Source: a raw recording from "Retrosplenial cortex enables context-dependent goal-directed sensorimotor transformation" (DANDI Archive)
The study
Thirsty head-fixed mice learn to lick for water within 1 s of a 3 ms whisker deflection, but only while one of two background noises plays; licking after a 10 ms tone is always rewarded. The authors image the left dorsal cortex through the cleared skull and ask how context changes the flow of cortical activity from sensation to movement.

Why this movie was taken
It is one of many sessions, from a calcium-insensitive control, awake female mouse PB192. The marker is GFP (line inferred), so brightness changes reflect blood, movement or stray light, not calcium. One panel shows change from baseline (dF/F), black -1.9% to white +4.1%, each pixel's 25th percentile subtracted, with no haemodynamic, motion or bleaching correction. Anterior is right, lateral up, midline along the bottom; the top right corner is outside the brain. Single cells are not resolved. Each frame averages 15 raw frames (0.15 s); the clip runs 0 to 29.85 s. Pixels are 27.8 µm, enlarged 2x. Brown noise, whisker rewarded. Events: whisker deflection 2.9 s, first lick about 3.4 s, water; tone 17.5 s, first lick about 17.8 s, water; tone 29.6 s. Other movements are not listed.

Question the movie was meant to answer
Without a calcium sensor, does brightness change around stimuli and licking, and if so where and when?

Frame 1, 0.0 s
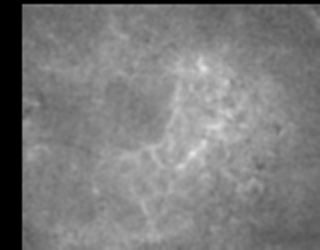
This is the left dorsal cortex of an awake, thirsty mouse, where sensory, motor and association areas lie under a branching net of pial arteries and veins. Normally a whisker deflection excites barrel cortex, activity spreads to whisker and then tongue-jaw motor areas, and the mouse licks. Active tissue also recruits blood: in other work, arterioles dilate within about a second and flow peaks later. GFP here cannot report calcium, but haemoglobin absorbs both its excitation and its emission light, so more blood should dim the cortex and less should brighten it. The session therefore asks how much signal blood and movement alone produce around whisker, tone and licking.

No stimulus has come yet; the whisker deflection is 2.9 s away. The cortex is already not uniform: most tissue sits modestly above its low-percentile baseline, while thin branching lines and patches in the central and anterior-central cortex are brighter still, beside a dimmer area just posterior. The branching pattern follows vessels, so those segments probably hold less blood, or are narrower, than at their dimmest moments. A slight brain shift could also brighten vessel edges, and one frame cannot separate the two. Ongoing vascular tone or earlier behaviour may have set this state.

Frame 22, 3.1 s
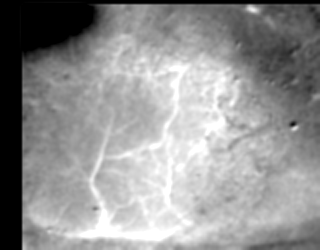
The mouse has probably begun to move in response to the whisker deflection at 2.9 s, before its first lick at about 3.4 s. Before the stimulus the cortex only wavered, its central vessels brightening by about 2.4 s. At 3.0 s the whole cortex brightens together by about 0.6%, without a focus over whisker barrel cortex. By 3.1 s the surface vessels and midline, probably including the venous sinus, exceed the tissue. GFP rules out calcium, and the dilation that normally follows activity would be slower and would dim the tissue.

Added stray light fits the broad change: vessels are dark at baseline, so the same extra light gives them a larger fractional change. Blood loss from large veins is a real alternative for the veins and midline, because in other mice draining veins lose haemoglobin early at locomotion onset, before arteries fill (PMC11931294), and most dural vessels constrict (PMC4181491). A paired dark and bright spot over the anterior cortex indicates a small shift of the brain or window. The sharply bounded blackout at the posterolateral corner looks like something blocking light, perhaps the ear. Vessel brightness alone is therefore weaker evidence for low blood volume than I first suggested.

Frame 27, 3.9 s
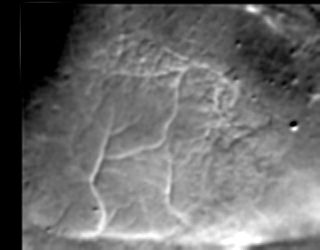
The mouse has gone from reacting to licking, and the head-fixed brain now appears slightly displaced. The broad brightening fades from 3.3 s, before the first lick at about 3.4 s. So rapid a reversal suits a brief movement or stray light better than blood; early arteriolar dilation could add to the later dimming, but this single band cannot isolate it. Vessels and the midline stay brighter than the tissue.

Just after the lick, by 3.6 s, vessels gain paired bright and dark edges and the anterior spot pair strengthens, both persisting to 3.9 s. This suggests a sustained shift, probably from jaw and neck effort; 0.15 s averaging would blur individual licks. The posterolateral blackout extends down the posterior edge, as a moving ear could do. Anterior cortex beside the midline brightens to about 3% while the far anterolateral border falls below its baseline. Tongue-jaw motor cortex, about a millimetre medial to that dark border, shares neither change, staying near 1.5%. Licking therefore brings a regional pattern without calcium, cause unresolved, but not one centred on tongue-jaw cortex.

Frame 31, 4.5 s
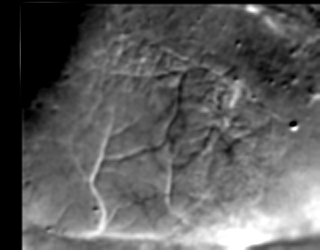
Blood is now probably filling the central cortex, the first change here that looks more vascular than mechanical. Around 4.1 s the central vessels are still brighter than baseline; from 4.2 to 4.5 s they darken, with fine branches and a star-shaped junction anterior to them, and the tissue between them dims. Extra haemoglobin would absorb more GFP light in just this way. The onset, about 1.3 s after whisker deflection and 0.8 s after the first lick, is compatible with arteriolar dilation. This single trial cannot say whether touch, licking or general arousal drives it.

Less stray light should also dim the posterior vein and midline, yet both stay bright. The anterior spot pair barely changes, arguing against a large new shift, though dark lines beside surviving bright edges leave room for local displacement as well as vessel widening. Anteromedial cortex meanwhile brightens further, and the posterior blackout enlarges, so movement or light effects probably persist alongside the blood.

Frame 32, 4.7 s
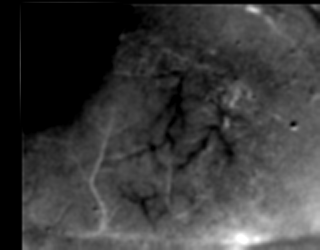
Dilating arterioles now look like the best explanation for the central darkening. Its vessels turn nearly black along their whole width, the anterior star-shaped junction deepens, and a second branching tree near the midline, faint at 4.5 s, becomes distinct. Meanwhile the bright vessel edges fade and the bright half of the anterior spot pair shrinks, so the brain is probably settling back. Displacement alone should have weakened these dark lines, not strengthened them.

The posterior vein and midline stay brighter than the tissue, though less so than before. Selective darkening of branching vessels while this draining path stays bright fits arteries filling first, although vessel identity is inferred from shape.

Light is also changing: the posterolateral blackout spreads inward, probably more ear shading, and broad dimming accompanies it. The anterior contrast softens as its medial part dims and its lateral part recovers, making movement or light a likelier source of that licking pattern than local blood.

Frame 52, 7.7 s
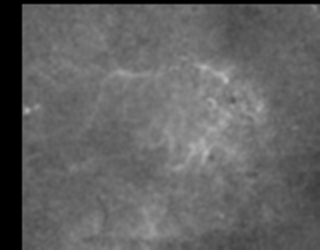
The cortex goes through a full wave of blood filling and emptying. The posterolateral blackout is gone by 5.1 s and the anterior spot pair nearly so, yet the branching vessels darken further. This separates blood from shading and displacement and strengthens the case for arteriolar dilation. By 5.7 s, about 2.8 s after whisker deflection, dimming has spread into the tissue between vessels, as expected if dilation also fills smaller vessels, although scattered light may widen it. Vessels reach the display's black limit, so neither their peak nor their true width can be read.

The dimming is centred medial and anterior to whisker barrel cortex, which dims about half as much. It probably covers the limb area, where arterioles dilate selectively when other mice run (PMC7556878). That favours movement over touch as the trigger, though licking and arousal remain possible.

Recovery is quick: the anterior tree fades before the posterior-central branches, and little dimming remains by 7.2 s. Central and anterior-central vessels then turn brighter than surrounding tissue, much as at 0.0 s. Arterioles have probably narrowed back to resting tone; an undershoot cannot be claimed, because the baseline is a low percentile. The posterior vein, bright earlier, is now faintly dark medially, perhaps late venous filling.

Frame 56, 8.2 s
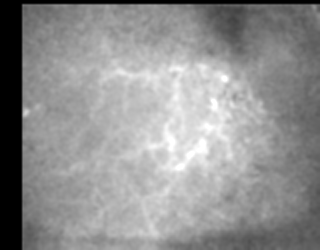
Blood is probably draining from the arterial branches again: without any listed event, the tissue brightens progressively from 7.8 to 8.2 s. The gain is largest along central and anterior-central branches, and fine branches near the midline emerge as bright lines. These resemble the trees that darkened after licking, so arteriolar narrowing, with less haemoglobin absorbing GFP light, fits well. The medial part of the posterior vein loses its faint dark contrast, perhaps because its filling has eased.

My 7.7 s suggestion that the arterioles had returned to resting tone was premature. This could be a rebound constriction after dilation, or ongoing vasomotion or an arousal change.

Uniform added light is unlikely, because the anterior midline stays dim and an anterolateral patch remains dark. That patch, and small spots that change within the anterior-central cortex, still allow local shading or slight displacement from an unlisted movement. Even without calcium signals, then, the cortex brightens substantially about five seconds after the whisker stimulus.

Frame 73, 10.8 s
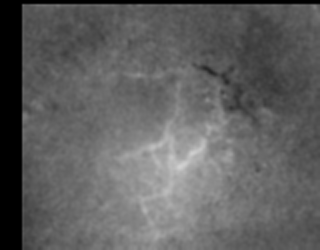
The cortex refills with blood unevenly: an anterolateral vessel tree probably dilates while central branches remain constricted. The widespread brightening of 8.2 s fades mostly by 9.2 s, probably as blood returns to the tissue, though falling stray light could contribute. Central branches stay brighter than their surroundings throughout, so their narrowing outlasts the tissue change.

From about 9.8 s a thin branching vessel begins to darken anterolaterally; it is distinct by 10.2 s, and by 10.8 s it is nearly black over a longer, forked course. It has no continuous bright partner edge, so local filling fits better than displacement. The opposite states of the two trees argue against one uniform change in vascular tone.

An unlisted movement comes after this filling has begun: from 10.3 to 10.6 s the midline, posterior vein and tissue brighten while the anterolateral border darkens, much as at 3.1 s but without the posterolateral blackout. The movement therefore cannot have started the dilation, though it may have deepened it. Spontaneous vasomotion or an arousal change without visible movement is likelier. Without a calcium sensor or listed event, vessels thus produce strong, regional signals.

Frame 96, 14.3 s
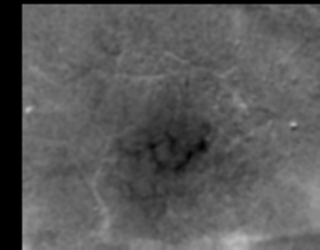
Two unlisted movements, just over a second apart, precede a strong filling of the central arterioles, without any whisker deflection or tone. First, tissue around the anterolateral tree dims by 11.4 s, and the central branches lose most of their brightness about a second after the movement at 10.5 s, probably relaxing toward resting width.

From 11.5 to 11.7 s the posterolateral blackout, bright midline and posterior vein, and anterior spot return, closely matching the first lick; by 11.8 s the spot and vessel edges reverse, so the brain probably shifts back. Tissue then brightens, and only a faint central dimming appears by 12.9 s, so this movement brings little filling.

The same signs start again from 12.7 s, with the blackout present from 12.9 to 13.2 s and reversed vessel edges recurring from 13.5 to 14.1 s. Central dimming begins by 13.9 s, and by 14.3 s the central branches are nearly black. That lag, a little over a second, resembles the first trial and favours dilation over shading, which has already gone. Displacement alone would give paired edges, not dark trunks.

Touch and reward are therefore not required for this response; movement or accompanying arousal may suffice, although an unlisted lick remains possible.

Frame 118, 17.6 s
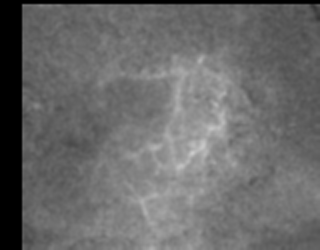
The central arterioles have completed another dilation and narrowed again, probably expelling the blood that filled them after the presumed movement. They darken most near 14.6 s, fade by 15.3 s, and the same branches stand brighter than the tissue by 16.5 s. This reversal within two seconds resembles the cycle after the first lick.

The narrowing is staggered: lateral and anterolateral branches brighten clearly by 15.9 s while the central arbor is still dim. Recovery may travel along the arterial tree from its lateral supply, although the medial tree also lightens early. The posterior vein, bright at 14.3 s, becomes a dark line by 15.3 s, and the midline darkens with it, as late filling of the veins and sinus would do. The vein is dark again from 16.5 to 17.0 s, but the anterior midline and its cortex dim then too, so a light or posture change may contribute.

By 17.6 s the tissue brightens further, and the vein and anterior midline lose their darkness. The tone came only 0.1 s earlier, too soon for a vascular response; ongoing drainage or a stray-light change is likelier. The tone therefore reaches a cortex whose brightness is already moving.

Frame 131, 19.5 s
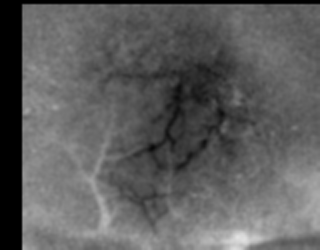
The tone-triggered lick is followed by another arteriolar dilation, so whisker touch is not needed and the movement or arousal accompanying licking is the likelier driver. From 17.7 s, about when the first lick comes, the posterolateral blackout, bright midline and vein, and anterior spot pair return; sharper vessel edges from 18.0 s suggest displacement. As these signs fade, tissue and central branches brighten further, peaking at 18.8 s. Returning light, lingering constriction, or both could do this.

Blood then fills the arbor. A short anterolateral segment is dark by 18.9 s, about 1.1 s after the first lick; the central and medial trees darken at 19.2 s, and the more posterior lateral segment follows at about 19.3 s. The filling therefore does not simply enter from the lateral side; staggered local demand or local tone fits better. The movement signs have already gone, so displacement is a poor explanation. The posterior vein even gains contrast from 19.1 to 19.6 s, while the arterioles fill and after shading and displacement have ended. That supports the vein holding little extra blood until later.

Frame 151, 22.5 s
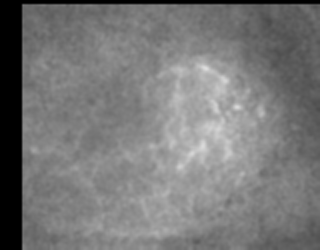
The arterioles finish their tone-lick dilation and narrow again. The central and medial trees are darkest near 19.8 s, about 2 s after the first lick, and dimming has spread into the tissue between them by 20.1 s. Most of it clears by 20.6 s, so emptying is as quick as after the first lick. Anterior-central branches brighten first, by 21.0 to 21.5 s.

From 21.6 to 21.9 s the cortex briefly shows the lick pattern in reverse. Anteromedial cortex and midline blacken, the posterior vein and a second medial vessel turn sharply dark, and the anterolateral border brightens, with no posterolateral blackout. The mouse has probably shifted posture the other way, or stray light has dropped; a sudden venous refilling could add to it. Because the whole medial cortex darkens too, a dark vein is weaker evidence for late venous filling than I thought.

The lateral segment and its surroundings remain dim at 22.1 s, contradicting my suggestion that recovery travels from the lateral supply; local tone probably sets the order. By 22.5 s the anterior-central arbor and tissue brighten together, as at 8.2 s. The dim anterolateral border argues against uniform stray light, favouring constriction or vasomotion, though bright anterior spots allow slight displacement.

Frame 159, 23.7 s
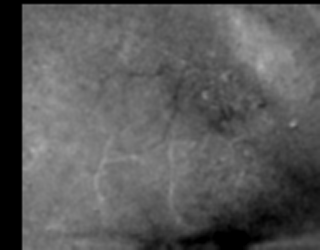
The mouse probably makes another unlisted movement, and about a second later the arterioles begin to fill. At 22.6 s the posterolateral blackout, bright midline and bright draining veins return within one frame, as around both listed licks. The anterior spot pair reverses polarity by 22.9 s, so the brain probably shifts one way and then the other. My 22.5 s brightening came just before this, so early movement may have contributed to it alongside any rebound constriction.

The blackout is gone by 22.9 s and the vessel brightness fades through 23.3 s. By 23.7 s, 1.1 s after onset, a lateral segment and the lateral part of the central tree turn dark while two medial vessels, probably veins, stay bright. The lateral segment leads slightly here, whereas it followed the central tree after the tone lick, so the filling order is not fixed.

The anteromedial cortex and midline also blacken from 23.3 to 23.6 s as an anterolateral band brightens. This broad pattern ignores vessel branches and repeats the reversed contrast of 21.7 s, so changed posture or lighting is likelier than blood.

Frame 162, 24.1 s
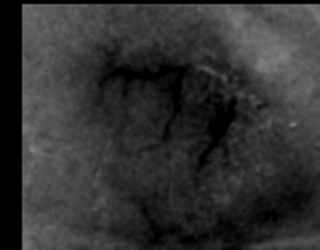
The arterioles dilate quickly across the central cortex, about as strongly as they did near 14.6 s, again after a presumed movement without a listed stimulus. Between 23.7 and 24.1 s, about 1.1 to 1.5 s after its onset, the lateral segment and central tree go from faint lines to nearly black trunks, and darkening extends along the central branch into its finer medial fork. The anterior-central trunk fills alongside them, and a separate tree near the midline appears by 24.0 s. Filling therefore probably spreads within each tree from several supplies, rather than as one lateral wave. The clipped black and scattered light prevent reading true vessel widths.

Tissue between the arterioles dims too, probably as smaller vessels fill. The two presumed veins lose brightness without turning dark, so fading stray light or early venous filling could explain them. The anteromedial blackening softens as the arterioles deepen, supporting a separate posture or lighting cause.

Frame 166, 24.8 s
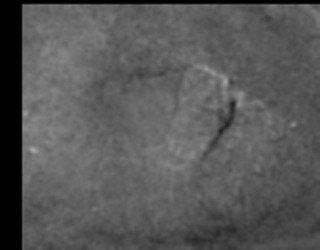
The arterioles empty as fast as they filled, probably by narrowing, but not all together. The lateral segment and central tree are still nearly black at 24.3 s, then fade to faint lines by 24.8 s, while the anterior-central trunk thins but stays dark. Added stray light could weaken vessel contrast too, but it should not spare one trunk. The trunk's apparent shrinkage partly reflects release from the black display limit.

A branch between the central tree and that trunk brightens, suggesting neighbouring segments hold different tone; the bright patch against the trunk's upper end could instead be slight displacement.

The more posterior presumed vein, bright at 24.1 s, is faintly dark by 24.4 to 24.6 s, as the arterioles clear. This revives late venous filling, which my 24.1 s note left open. Meanwhile the anteromedial blackening and anterolateral band fade together, so settling posture or lighting probably contributes to the rapid tissue brightening.

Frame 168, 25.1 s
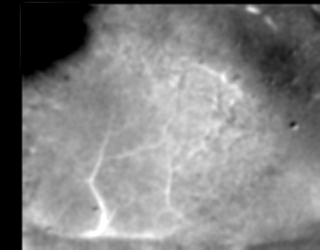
The mouse probably makes another unlisted movement, only about 2.4 s after the last, so the arterioles have barely emptied when it begins. The posterior vein, a more anterior medial vessel and the midline brighten by 24.9 s, and the anterior spot pair reappears. The posterolateral blackout follows at 25.1 s, as the vein and midline reach the display's white limit. Brightening and displacement therefore start before the shading, which cannot be their cause; the presumed ear movement may be a later part of the same action.

The anterior-central trunk breaks from a nearly black line into faint fragments within 0.15 s. Continued narrowing may contribute, but added light and displacement probably mask its remaining blood. Rapid venous emptying cannot be excluded, though added light also fits the brightening tissue. Anterolateral cortex instead darkens while medial cortex brightens, much as around the first lick, supporting a movement-linked pattern without calcium. Renewed arteriolar filling about a second from now would support that coupling.

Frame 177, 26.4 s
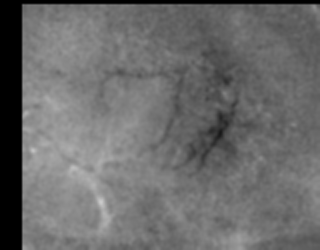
The arterioles fill again about a second after the presumed movement began, as the 25.1 s note anticipated, but far more weakly than at 24.1 s. Movement signs peak at 25.2 s, when the blackout is larger and the vein and midline whiter, and are nearly gone by 25.5 s. The anterior-central trunk shows only short dark branches at 25.8 s, so it had probably emptied more than I allowed at 25.1 s, although lingering light could still hide some blood.

The trunk and an anterolateral arc, beside a previously bright segment, form thin dark lines by 25.9 to 26.1 s. By 26.4 s the trunk is thicker and dark, and the lateral segment and central tree have joined as thin lines. This anterior-first order differs from that at 23.7 s, so local tone, perhaps including leftover dilation, probably sets the sequence rather than a fixed lateral supply. Vessels still partly dilated from the last cycle may also have had less room to respond.

The posterior vein stays brighter than its flanks by about 0.4% while the more anterior one fades into the dimming tissue. Shading and displacement have ended by then, so arterioles still appear to fill before the posterior drainage.

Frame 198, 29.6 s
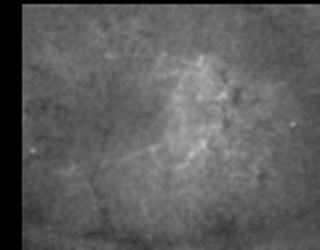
The arterioles empty and probably settle into a relatively narrow state, so the tone at 29.6 s again meets a cortex low in arteriolar blood. The central tree fades first, by 27.0 s, while the tissue dims broadly, as smaller vessels fill or stray light falls. The anterior-central trunk breaks up by 27.4 s, and its medial branches turn bright from 27.9 s while the lateral segment is still faintly dark. By 28.5 s the central arbor and a tree near the midline are bright; the midline tree then fades, but the central arbor holds.

From 28.8 to 29.0 s the mouse probably makes a small unlisted movement. Vessels gain paired edges, the anterior spot strengthens, and anteromedial cortex and midline brighten briefly, without a posterolateral blackout.

The posterior vein loses its brightness by 27.4 s and is dark from about 29.3 to 29.6 s, roughly 3 s after the arterioles filled. That is later than in earlier cycles and follows the small movement as the midline dims, so falling light or a separate venous change rivals late filling.

No movement signs accompany the tone yet. A bright central arbor also preceded the whisker deflection and first tone, perhaps because stimuli fall in quiet periods; such a pre-stimulus baseline would exaggerate later dimming.

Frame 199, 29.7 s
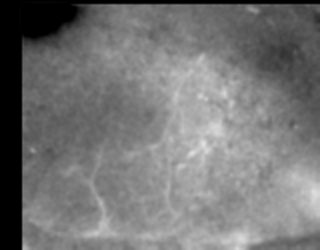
The mouse probably starts moving almost immediately after the tone, before any arteriole could respond to it. Between 29.6 and 29.7 s the posterolateral blackout returns, the anterior spot gains a dark partner, and tissue and midline brighten, as around both listed licks. No lick is listed here, so this could be preparation for one or a startle or orienting response.

The posterior vein flips from dark to bright in one frame, and a more anterior medial vessel appears with its fork near the midline. In other mice, large draining veins do lose haemoglobin early at locomotion onset, before arteries fill (PMC11931294), so part of this may be venous. A flip within 0.15 s, shared with the tissue and spot, still fits added light or displacement best. My earlier argument that bright veins showed arteries filling first is therefore weaker at movement onset, because movement can produce that brightness.

Anteromedial cortex brightens strongly while the anterolateral border darkens: a rapid regional pattern after a tone, without calcium, that could pass for motor activation. The clip ends too early to test whether arteriolar filling follows.

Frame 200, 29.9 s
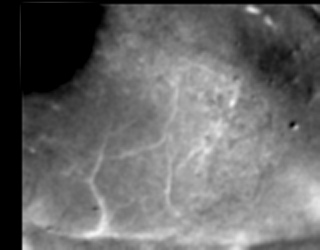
The mouse's post-tone movement is probably growing, still too soon for the arterioles to respond, about 0.25 s after the tone. The posterolateral blackout expands severalfold, with a soft dim margin, as an ear swinging farther over the window could cause. The anterior spot pair sharpens, so the brain has probably shifted further. The earlier tone lick came about 0.3 s after its tone, so this may be preparation for another, but no lick is listed.

The posterior vein and midline brighten further and finer tributaries emerge, although much posterior tissue dims. Added light combined with ear shading could do this, since dark vessels gain proportionally more; rapid venous emptying is less likely but not excluded. The central arbor stays bright, with no sign of filling.

Without a calcium sensor, then, this session holds two signals: a fast, regional movement-linked pattern within a few tenths of a second, and probable arteriolar dilation about a second later, which here falls beyond the clip.

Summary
In this cortex, arterioles set local blood volume, and haemoglobin dims GFP that cannot report calcium. Two kinds of change recur. The fast one probably comes from movement. Midline and veins brighten, anteromedial cortex brightens and the anterolateral border dims, usually with a posterolateral blackout and anterior spot pair. It follows stimuli (3.1 to 3.9, 17.7 to 18.6, 29.7 to 29.9 s) and recurs without listed events (10.3 to 10.6, 11.5 to 11.7, 12.7 to 13.2, 22.6, 24.9 to 25.2 s, weakly at 28.9 s); at 21.7 s it appears in reverse. Stray light, ear shading and displacement explain most of it. Some vein brightness may be real blood loss, as draining veins lose haemoglobin early at locomotion onset in other mice (PMC11931294).

The slower one is probably arteriolar dilation. Between one and one and a half seconds after most movement onsets, branching vessels darken, then the tissue between them dims: from 4.2, 13.9, 19.2, 23.7 and, weakly, 25.9 s. The signs at 11.5 and 21.7 s brought little filling, and an anterolateral tree began filling at 9.8 s, before any visible movement. Vessels clear within roughly one to three seconds. The cortex was therefore rarely at rest.

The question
Yes, brightness changes without a calcium sensor. The movie shows where and when clearly, but the causes only partly. Within 0.1 to 0.4 s of whisker deflection or tone, medial cortex, veins and midline brighten while the anterolateral border darkens. No focal whisker response appears, whereas a calcium-sensor mouse of this dataset shows one within 0.15 s. About 1 to 3 s after movement begins, central cortex darkens (4.2 to 6.0, 19.2 to 20.1 s). The centre lies medial and anterior to whisker barrel cortex, probably limb cortex, where arterioles dilate selectively with locomotion in other mice (PMC7556878). Whisker, tone and unlisted movements all drive it there. In another session of this mouse, a no-stimulus, no-lick trial showed neither signal. Movement or its arousal is thus the likelier driver, though licking and reward are not separated. Display clipping and a moving baseline prevent reliable amplitudes.

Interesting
1. Arterioles fill in changing order: the central and medial trees before the lateral segment at 19.2 s, the lateral segment slightly first at 23.6 s, the anterior-central trunk first at 25.9 s. Local tone, perhaps left over from the last dilation, may set the sequence. Moderately sure of the order, unsure of the cause. Two-photon diameter imaging of several branches would test it.

2. Central branches turn brighter than tissue after most dilations, and are bright before each stimulus. In this mouse's other session they also stay bright through several seconds without movement signs, so a narrow quiet-state tone is likelier than brief rebound constriction. Moderately sure. Aligning many sessions to filmed movement, with a fixed resting baseline, would tell.

3. The posterior vein stays bright while arterioles fill, even after shading and displacement end (19.1 to 19.6, 25.7 to 26.5 s), and darkens later (7.7, 15.3, 24.4 to 24.6, 29.3 to 29.6 s). Blood may reach it late, but it also darkens with the whole medial cortex at 21.7 s, when light or posture probably changed. Low confidence. Green reflectance at a haemoglobin isosbestic wavelength, with motion correction and light shielding, would tell.

